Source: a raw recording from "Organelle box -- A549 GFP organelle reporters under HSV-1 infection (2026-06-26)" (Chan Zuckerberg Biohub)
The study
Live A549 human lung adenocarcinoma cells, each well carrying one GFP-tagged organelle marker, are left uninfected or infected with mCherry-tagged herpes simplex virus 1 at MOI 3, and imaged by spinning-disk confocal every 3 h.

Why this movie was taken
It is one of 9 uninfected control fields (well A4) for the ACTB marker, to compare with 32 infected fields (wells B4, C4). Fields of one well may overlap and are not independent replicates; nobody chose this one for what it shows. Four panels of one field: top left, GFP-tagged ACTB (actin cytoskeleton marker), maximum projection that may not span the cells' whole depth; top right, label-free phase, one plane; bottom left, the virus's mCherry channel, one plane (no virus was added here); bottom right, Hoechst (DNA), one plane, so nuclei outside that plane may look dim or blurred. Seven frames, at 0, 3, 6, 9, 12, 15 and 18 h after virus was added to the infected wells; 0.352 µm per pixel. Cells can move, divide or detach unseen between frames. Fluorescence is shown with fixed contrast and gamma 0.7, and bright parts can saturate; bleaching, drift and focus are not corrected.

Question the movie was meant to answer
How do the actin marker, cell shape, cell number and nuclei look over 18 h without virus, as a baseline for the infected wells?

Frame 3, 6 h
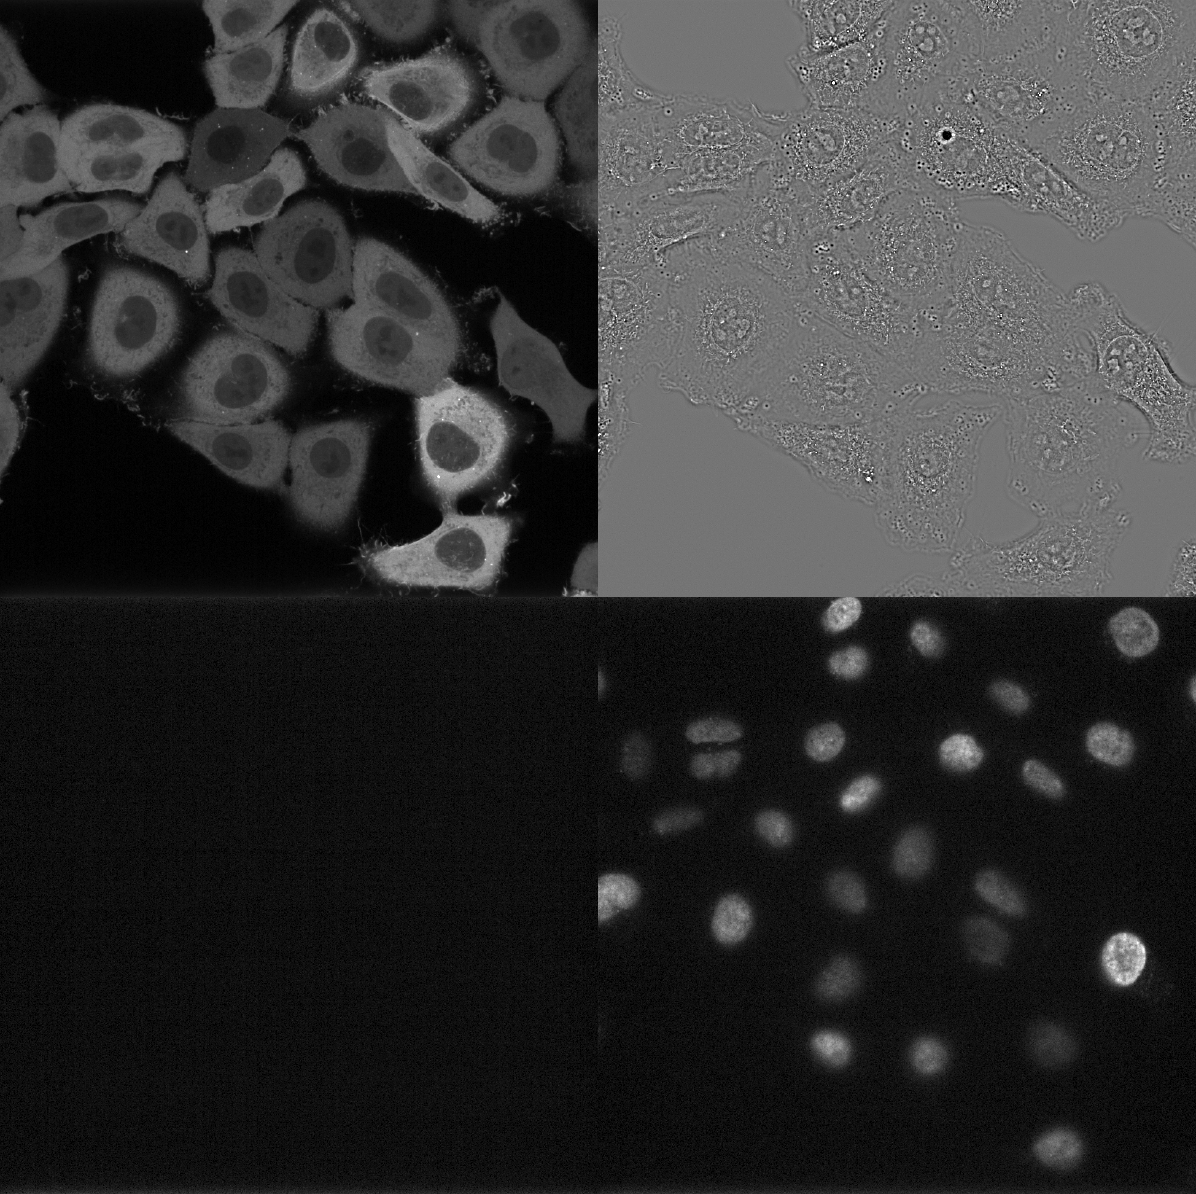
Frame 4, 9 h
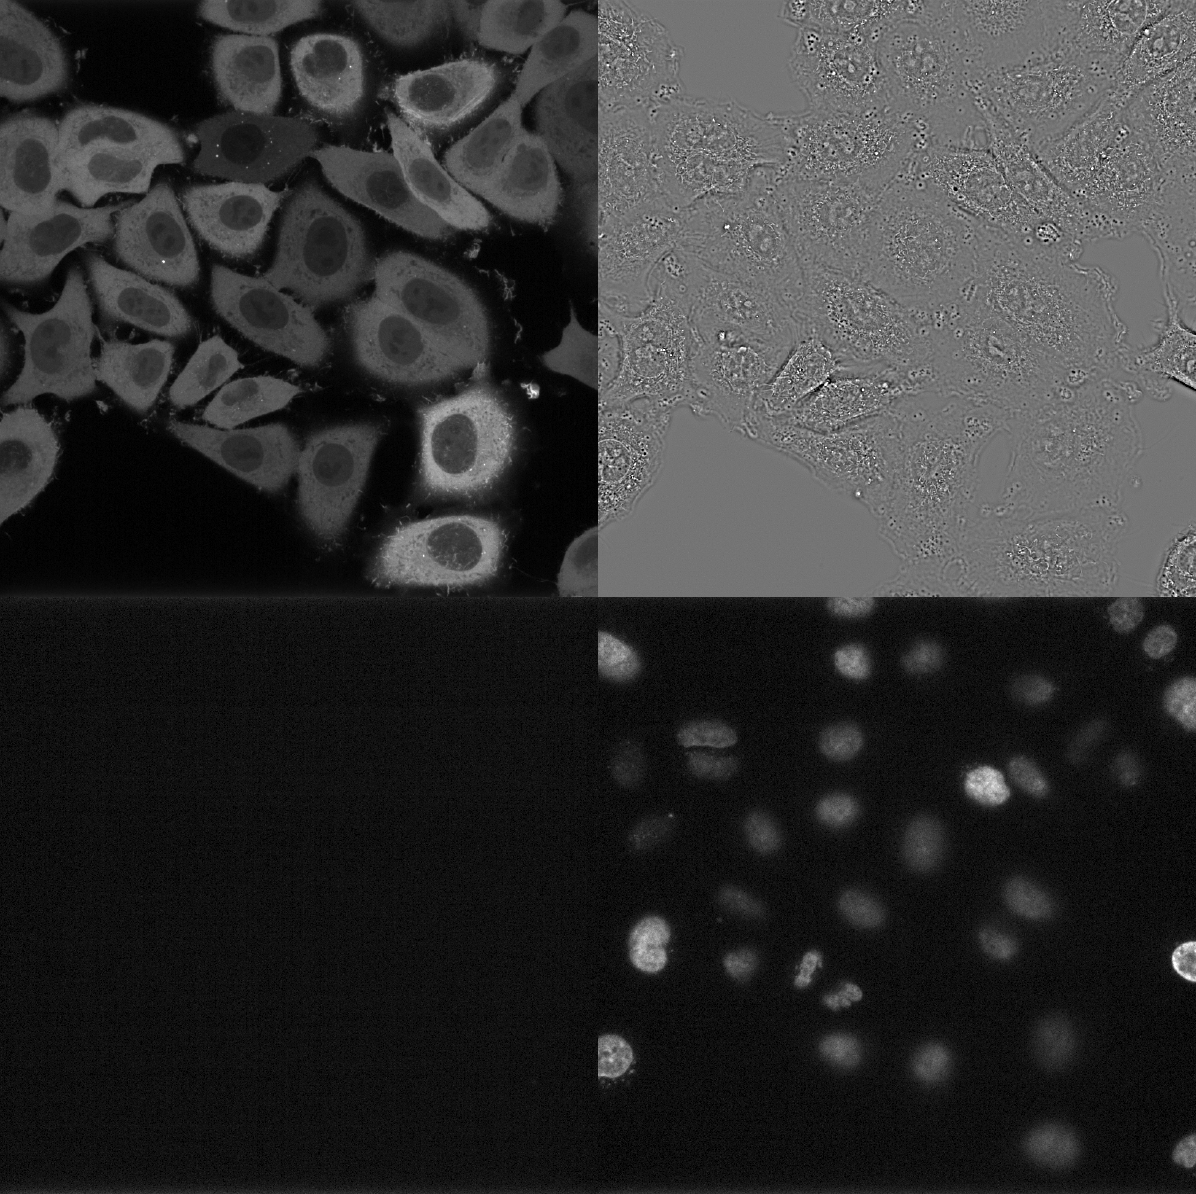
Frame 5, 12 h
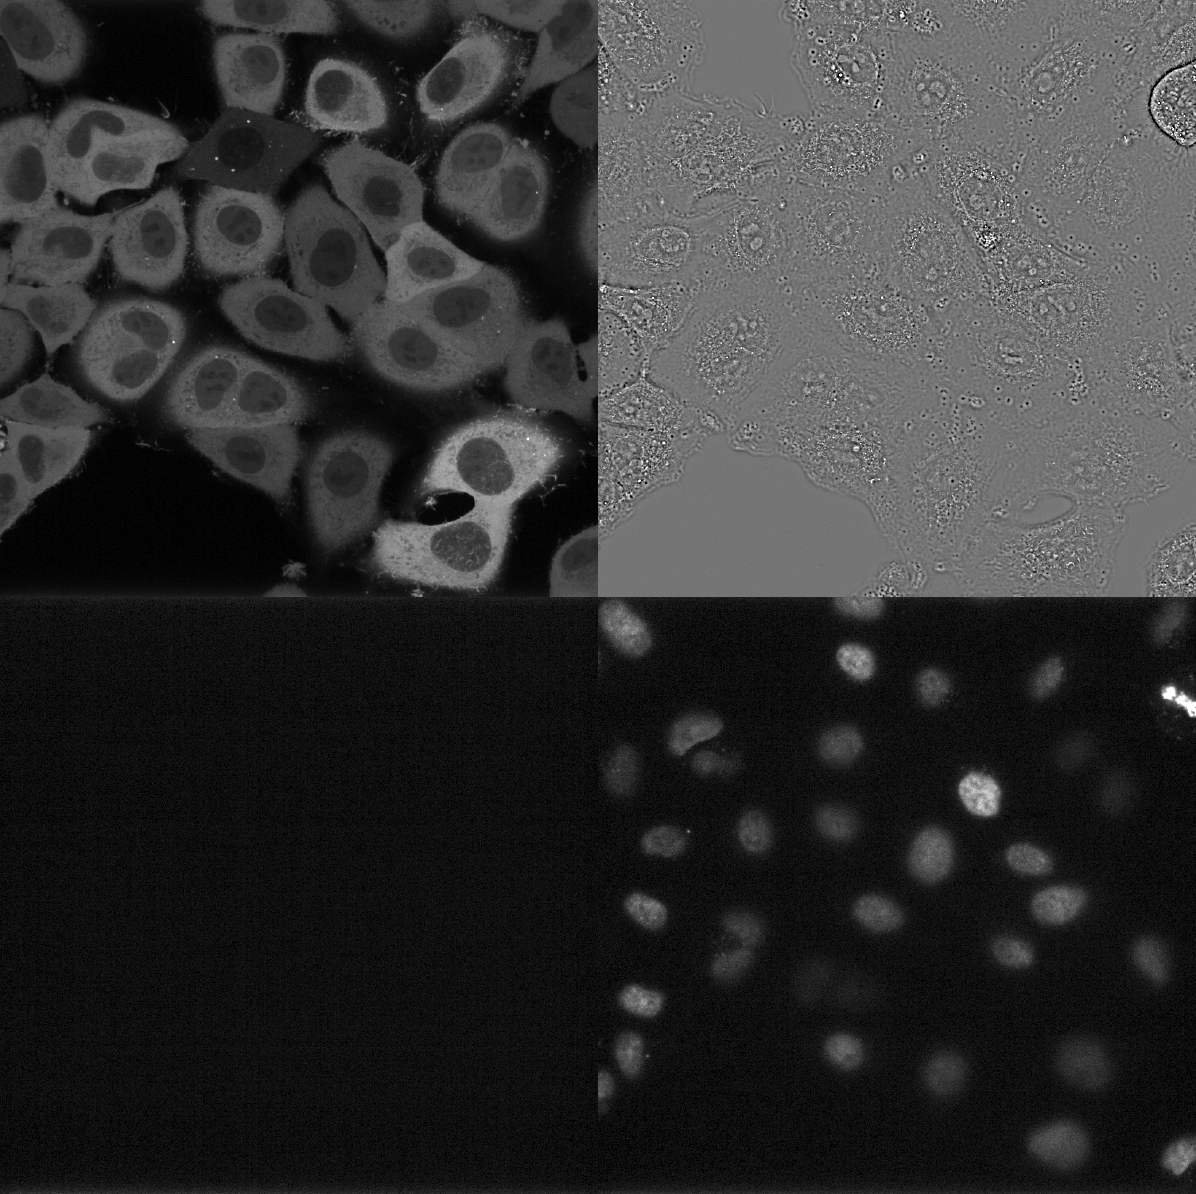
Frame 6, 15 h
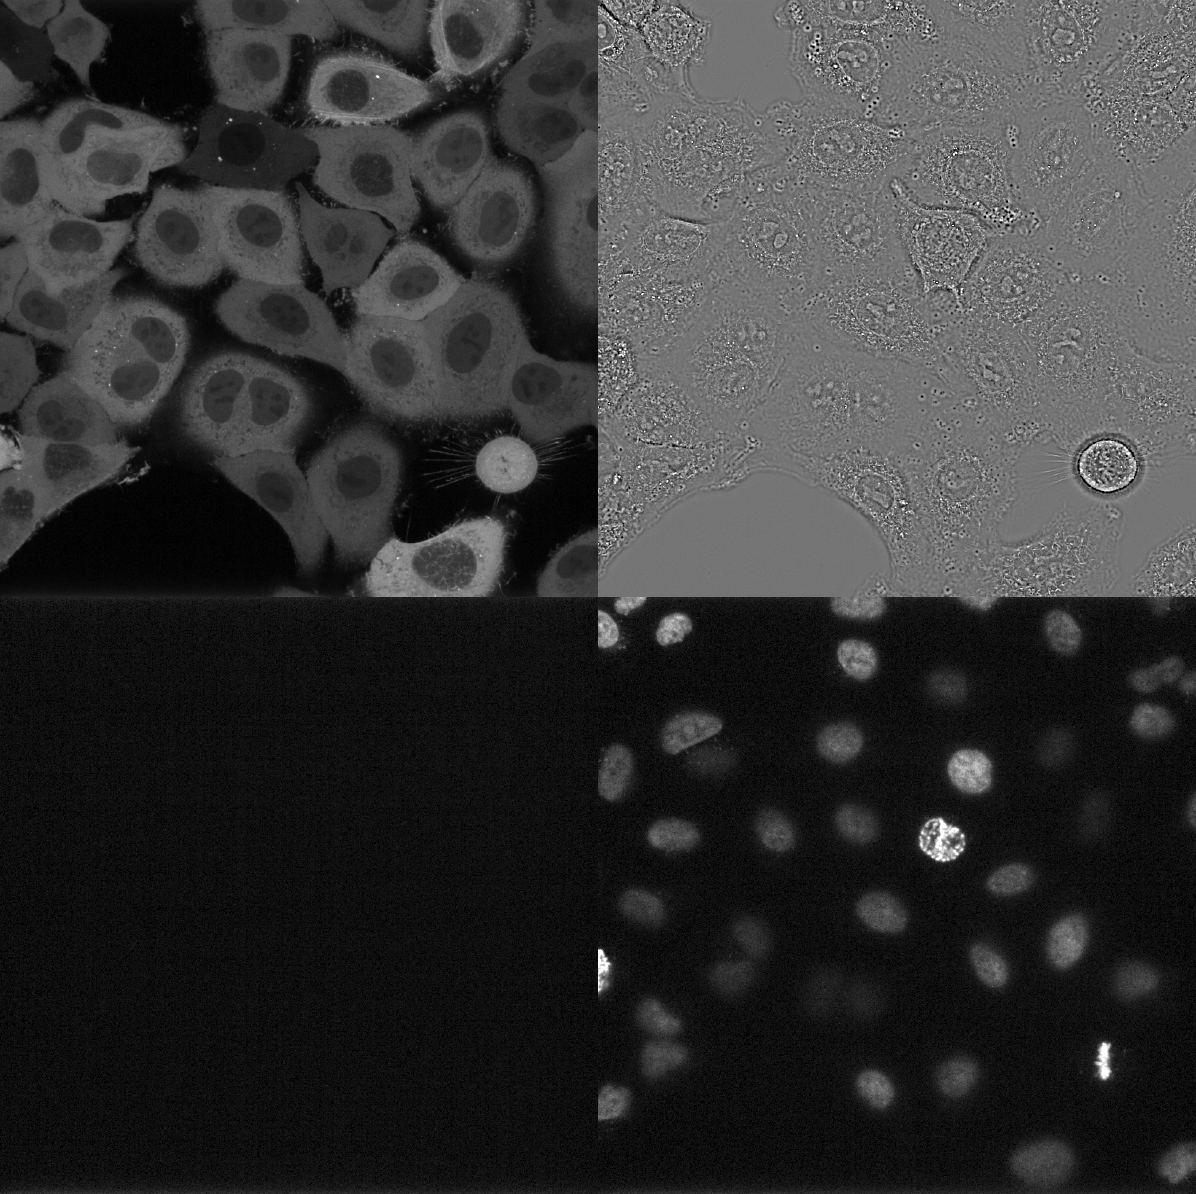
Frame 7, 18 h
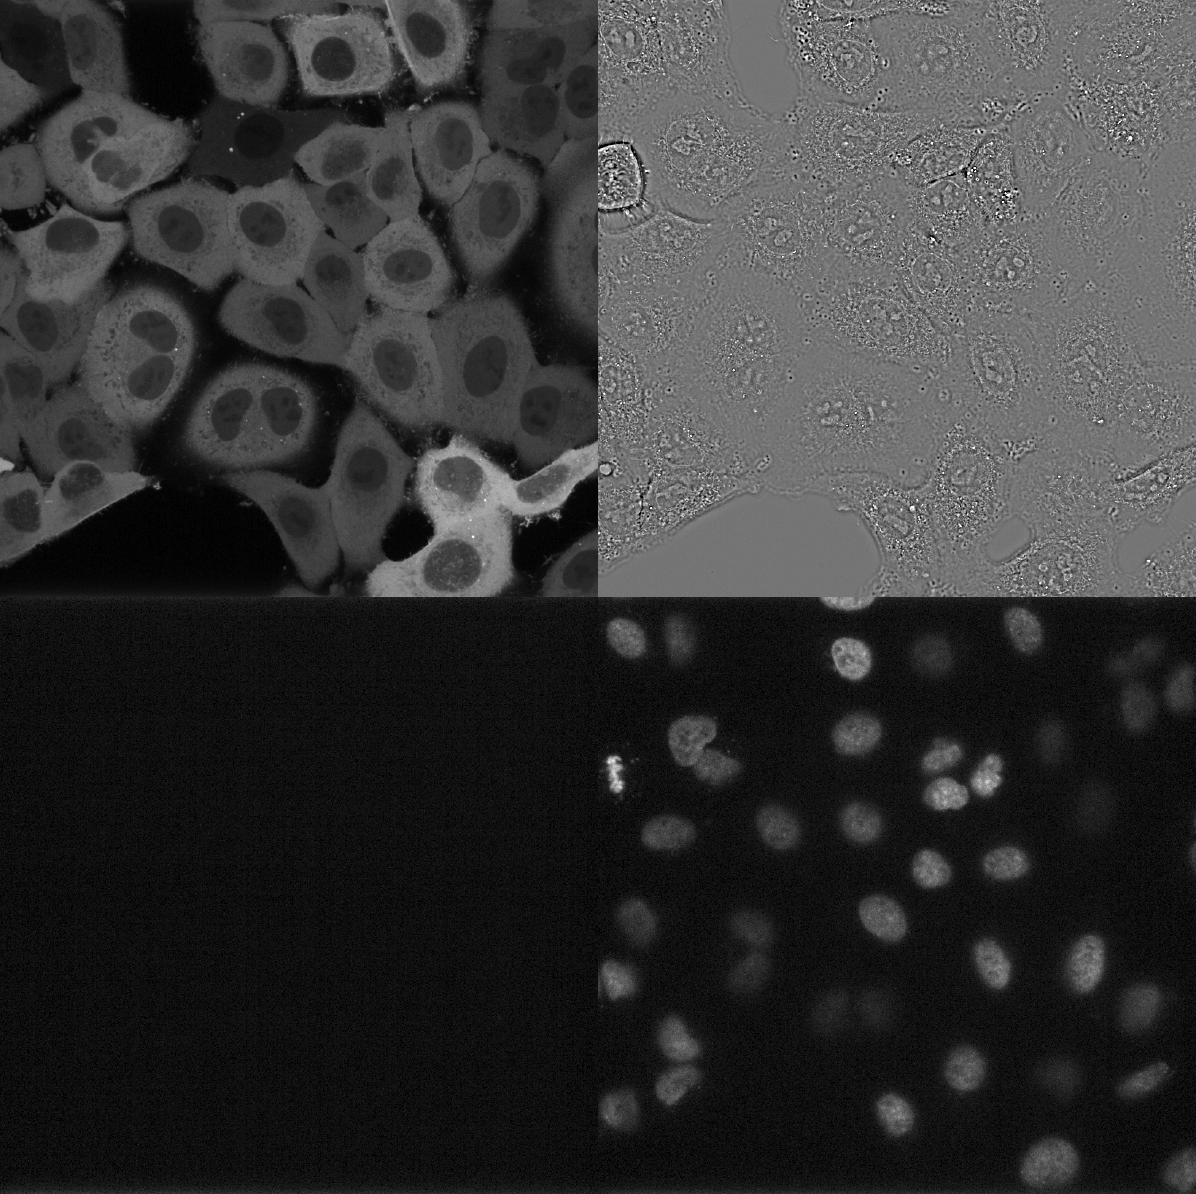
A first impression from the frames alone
Separate-looking sister cells become smooth doublets with two nuclei and no visible boundary. Seen: at 9 h the two pairs are four small, separately outlined cells with dark gaps between sisters. At 12, 15 and 18 h each pair has one rounded outline around two GFP-poor nuclei, with no seam in ACTB-GFP. Inference: late furrow or bridge regression after apparent separation could have made two binucleate cells in an uninfected control. Tightly overlapped sisters remain possible: two overlapped central cells looked nearly fused at 6-9 h and later separated. This matters for the infected wells, where paired nuclei could be mistaken for virus-induced fusion.

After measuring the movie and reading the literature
Daughter cells that parted appear to merge again
In one uninfected field of lung cancer cells, two neighbouring pairs of daughter cells that looked separate at 9 hours each appear at 12 to 18 hours as one smooth outline with two nuclei, probably because the last step of division failed, though no test of a shared cell interior could be made.

Cells finish division by cutting the thin bridge between daughters. If that last step fails, the bridge can widen again and leave one cell with two nuclei. The first reader suspected this in an uninfected control. The decisive tests, a membrane marker, a z-stack or cytoplasm exchange, cannot be run on these files, and my automatic seam score failed its own control. What follows rests on inspection.

The described appearance is there in 2 of 2 named pairs. At 6 h two large cells sit near the lower-left edge. At 9 h four small cells occupy their place, with dark gaps between them in ACTB-GFP; one pair has compact, bright DNA typical of just-finished mitosis. At 12, 15 and 18 h there are two smooth outlines, each with two nuclei and no line that I can see between them. Nuclear sizes, brightness and a raised nucleus-to-cytoplasm ratio fit two divisions, but the ratio is not specific, and the upper-left daughter's nucleus is larger than its presumed sister's. Lineage across 3 h gaps is inferred.

The main doubt is a hidden boundary. Of 3 other touching pairs viewed closely, 2 show a GFP line, step or gap. The third, in field A_4_0, has no clear GFP seam although a phase line may remain. Short phase streaks also lie near the left doublet's nuclei. I therefore put true binucleation at about 70%, lower than the smooth outlines alone suggest.

The projection matters in both directions. It may hide two overlapping cells at 12-18 h. It also hardly shows thin lamella, so the gaps at 9 h do not prove complete separation. Late bridge regression, about 60%, is the simplest route; the bridge and its regression were not seen, and the cause is untested.

No clean repeat was found in 3 of 3 other uninfected fields, all from the same well, and divisions were not counted. One cell in A_4_0 keeps two nuclei from 0 to 12 h, with a single rounded cell in its place at 15 h, so apparent binucleate cells occur here without virus. Infected fields were only glanced at. The caution is limited: in this uninfected well, two nuclei in one outline arose without virus.

The record has no paper and does not mention this. Late regression is already shown in binucleating human hepatocytes (PMC11090133), and failed abscission in tumour cells (PMC5192180). What is new is only another probable case, in A549 ACTB-GFP cells.

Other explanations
1. Closely apposed or overlapping sisters, still two cells (about 25%). For: the seam score could not see known seams; the A_4_0 pair shows that a GFP seam can be lost while a phase line may remain; a projection can hide overlap. Against: one smooth rim and shared organelle zone in 2 of 2 doublets for three frames, unlike the central and upper-right pairs.
2. Fusion of fully separated daughters after abscission (about 7%). For: wide dark gaps at 9 h, especially A-B. Against: thin lamella seen in phase is dark in GFP, so a bridge may be hidden.
3. Wrong lineage, e.g. A is undivided L and R made three cells (about 5%). For: A's nucleus is larger and looks more interphase-like than B's. Against: A and B have equal ratio (0.54) and similar cytoplasmic GFP, and A's nucleus is smaller than L's.
4. Drift, frame or display artefact (under 2%). Against: neighbours stay recognisable from 6 to 12 h.
5. Virus-induced fusion: no virus was added to this well; the mCherry panel looks dark in the supplied sheet but I did not measure it.

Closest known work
Nearest, opened at passages: PMC11090133. Human hepatocyte organoids start cytokinesis normally, then regress the furrow late and become binucleate, in 5-8% of M phases. Same: late regression in human cells without virus. Differs: hepatocytes, membrane and tubulin markers, time-lapse that resolves the regression. What is left as new is only the setting: a probable instance in A549 ACTB-GFP cells, two neighbours in one 3 h interval.
Also opened at passages: PMC5192180, DLD1 cells, failed abscission gives binucleate cells, 4.07% binucleate in the GFP-Aurora B WT line. PMC5438690, failed cytokinesis gives binucleate tumour cells in spheroids, fewer in 2D. PMC4910772, nanotube-induced binucleation in MDA-435, virtually no abnormal cells in untreated controls. PMC2893098, no match for the words searched.
Opening or abstract only, not opened: PMC8699595, PMC12217976 (abscission checkpoint), PMC6702736 (furrow regression in detached cells), PMC13047055 (daughter re-coalescence in engineered mouse cells), PMC10620154 (light-induced mitotic defects).

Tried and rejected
Path-based seam score: failed its positive control, so it supports neither side. Oriented-line filter: noisy, picture only. Strip medians between nuclei: strips left the cell or crossed nuclei. Total Hoechst as a lineage test: not used, single plane and focus-dependent. A_4_4 split-nucleus cell as a repeat: rejected. A_4_2 pair with two nuclei at 18 h after one nucleus at 15 h: no later frame, not scored. Sixth movie C_4_4: refused, limit reached. Not run: count of all divisions and outcomes, scoring of infected fields, measurement of the mCherry panel.

